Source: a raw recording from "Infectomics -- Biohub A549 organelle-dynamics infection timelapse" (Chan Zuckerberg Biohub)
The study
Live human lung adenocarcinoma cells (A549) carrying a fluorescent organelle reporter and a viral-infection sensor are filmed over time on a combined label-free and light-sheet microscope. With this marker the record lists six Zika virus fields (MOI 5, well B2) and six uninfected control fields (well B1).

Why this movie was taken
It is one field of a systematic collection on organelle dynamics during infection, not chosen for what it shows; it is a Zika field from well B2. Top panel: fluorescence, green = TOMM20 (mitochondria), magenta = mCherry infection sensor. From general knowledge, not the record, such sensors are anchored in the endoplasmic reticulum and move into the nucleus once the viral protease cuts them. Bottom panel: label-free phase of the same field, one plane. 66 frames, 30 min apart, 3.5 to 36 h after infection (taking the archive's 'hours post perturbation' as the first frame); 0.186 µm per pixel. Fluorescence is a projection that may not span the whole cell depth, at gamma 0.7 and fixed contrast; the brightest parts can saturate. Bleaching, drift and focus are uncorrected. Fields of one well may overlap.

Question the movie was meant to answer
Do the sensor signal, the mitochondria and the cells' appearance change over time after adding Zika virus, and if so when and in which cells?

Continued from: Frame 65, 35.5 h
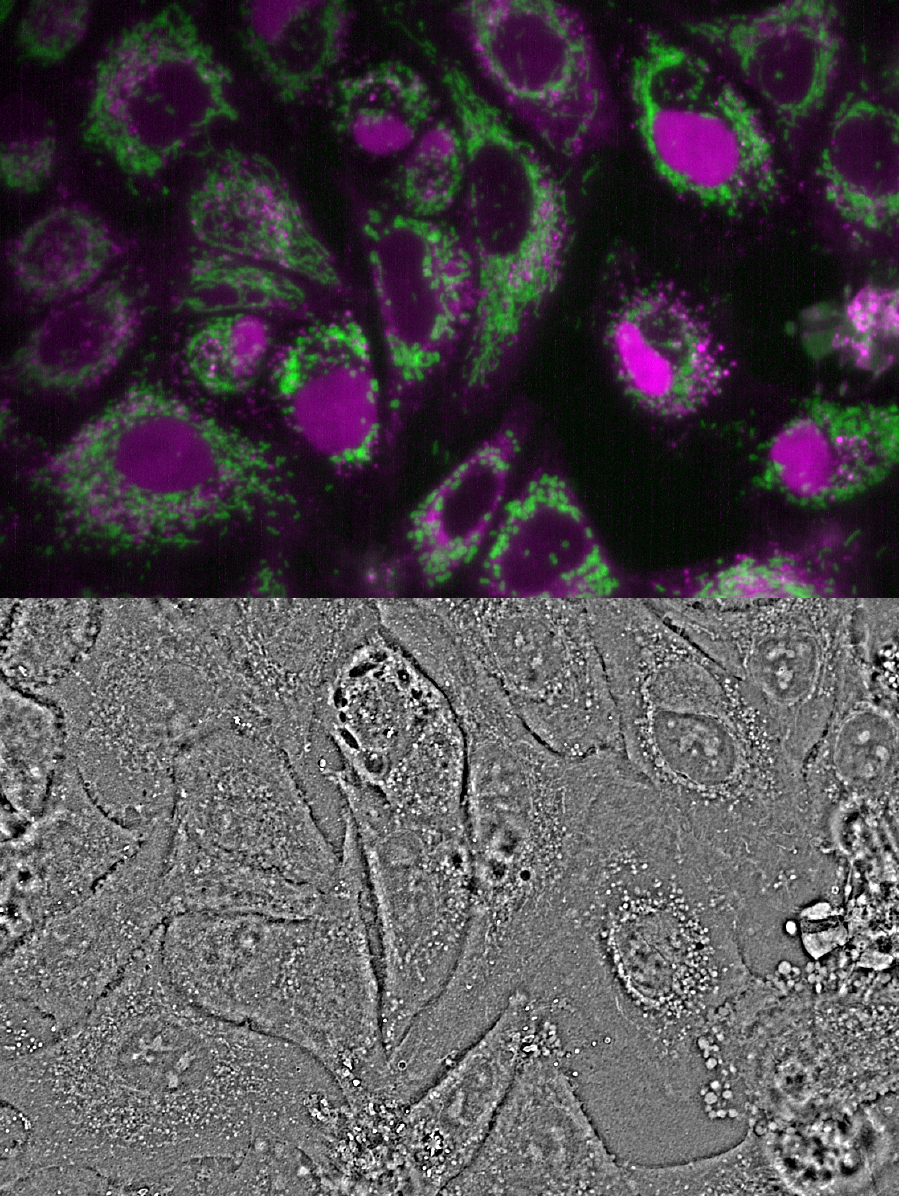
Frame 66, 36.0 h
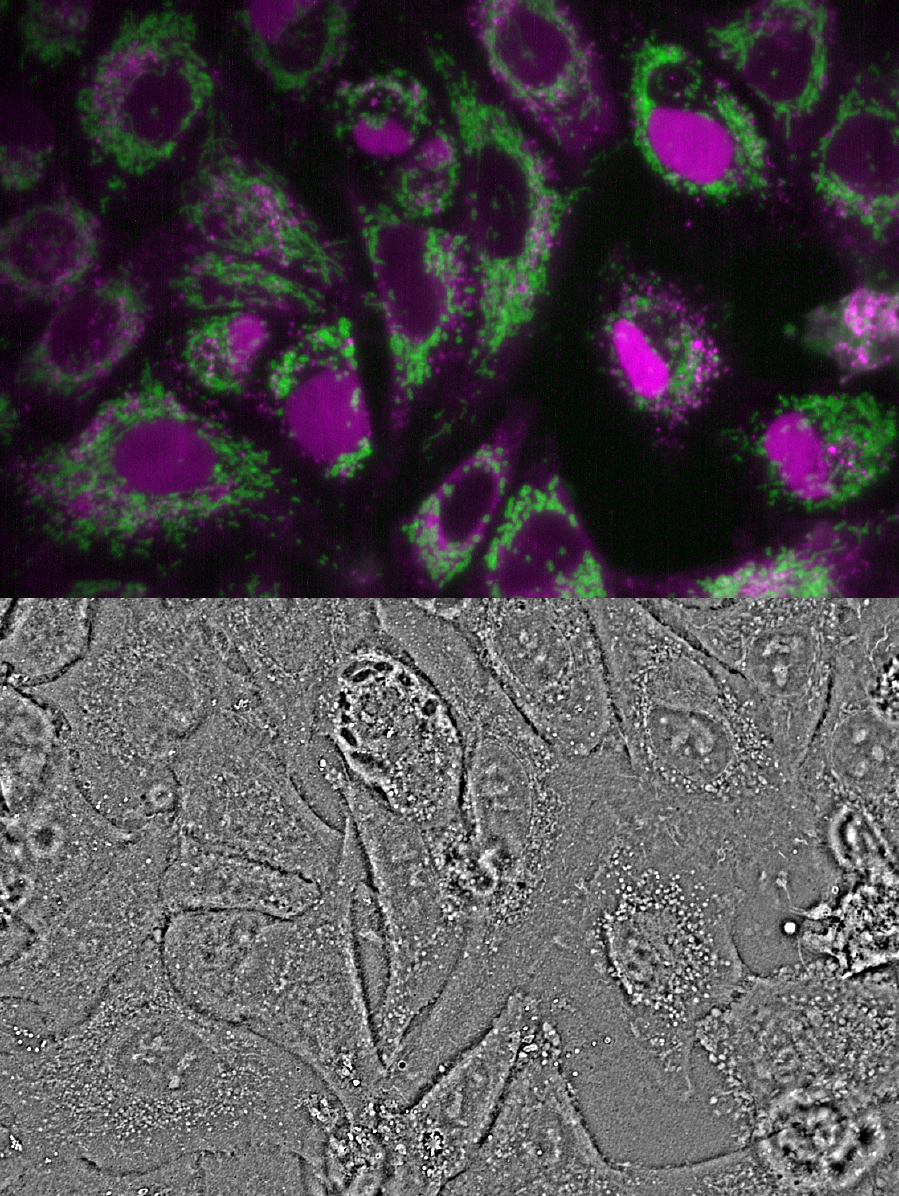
The infected culture ends as a mosaic, with persistent sensor cleavage in some cells, damage in a few and near-normal neighbours. The vacuolated cell left of the tapered cell, one of the two sensor-positive sisters, rounds its pointed outline within this half hour. Vacuoles still line its margin but no longer expand, and its nucleus keeps moderate mCherry. Swollen ER is possible, but no marker identifies these vacuoles, and its sister has not formed any.

The lower right-hand candidate weakens my reading of progressive damage. Its granular cytoplasm again reaches the area where vesicles lay, its nucleus partly re-expands, and mitochondria fill much of its mitochondria-poor area, so the contraction was at least partly reversible and that area is not a fixed compartment. In the left candidate, mitochondria and puncta also encroach on the pocket beside its narrow, bright nucleus; the upper candidate's pocket persists. The lower-left nucleus still brightens slightly, to about twice its 25 h level, favouring late cleavage.

Some of the dead right-edge cell's pale blebs disappear, probably ruptured or detached. Dim-nucleus cells retain extended mitochondrial networks, so sensor cleavage and organelle change remain cell-specific here.

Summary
Zika virus makes its proteins as a polyprotein at the ER, where the viral protease cuts it. A sensor of the usual design would then release mCherry into the nucleus, while TOMM20 reports mitochondrial arrangement. Until about 10 h the A549 cells migrated, divided and remodelled mitochondria with dim nuclei. Nuclear mCherry then rose in four cells almost together, three in the right-hand group and the puncta-rich cell, from 10 to 11 h to about three times baseline or more by 19.5 h. A dim-TOMM20 cell followed at 14 to 15 h, the two daughters of an 8 h division between 15 and 21 h, the puncta-rich cell's neighbour between 27 and 31.5 h, and the lower-left cell after about 32 h. Other, dim-nucleus cells divided until about 34 h. Sensor-bright cells mostly stayed attached and kept TOMM20-labelled mitochondria, some with mitochondria-poor areas beside the nucleus. One sensor-positive upper-edge cell condensed its nucleus at 21 h and broke up by 23.5 h; a dim right-edge cell blebbed by 33.5 to 34 h; one sensor-positive sister became vacuolated from 34.5 h.

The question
The sensor signal clearly rises, asynchronously and in some cells only. Frames at 3.5, 10.5, 19.5 and 25.5 h show the early cells, and 25.5 versus 36 h the later ones. Neighbours that stay dim argue against a field-wide change, no interphase nucleus in two uninfected fields sampled over the same hours came to stand out like these, and a second field from the Zika well gains many bright nuclei. The signal is therefore probably Zika-dependent, although one well per condition was compared and virus was not stained. Mitochondria and cell appearance also change, but transport, division and focus produce much of this. Connected mitochondrial stretches became shorter in the left, lower and puncta-rich cells but not in the upper one, so no uniform mitochondrial response is established. Damage cannot be firmly assigned to Zika, and dim cells cannot be called uninfected.

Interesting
1. Mitochondria-poor areas form beside bright nuclei, clearest in the upper right-hand cell from 22 to 36 h. In A549 cells, Zika replication vesicles cluster on one side of the nucleus (PMC13288479), but puncta inside and partial refilling in the lower cell leave a Golgi-endolysosomal region open. Confidence is moderate for the pattern, low for identity. Staining dsRNA, NS3, ER, Golgi and LAMP1 would test it.

2. Two sisters born at 8 h brightened in parallel, suggesting inherited infection, and once bright no followed cell was seen to divide, while dim neighbours did. Protease-active infection may stall the cycle, or slowly cycling cells may turn positive sooner. Confidence is low, with so few cells; a FUCCI reporter tracked across all fields could order the events.

3. Damage does not simply follow sensor brightness: the right-edge cell died without clear nuclear gain, while the brightest cells here survived, although a moderately bright upper-edge cell died. Sensor level, bystander signalling or background death could explain this. Confidence is moderate for the mismatch, low for cause. A caspase reporter, viral RNA staining and death counts in control fields would help.

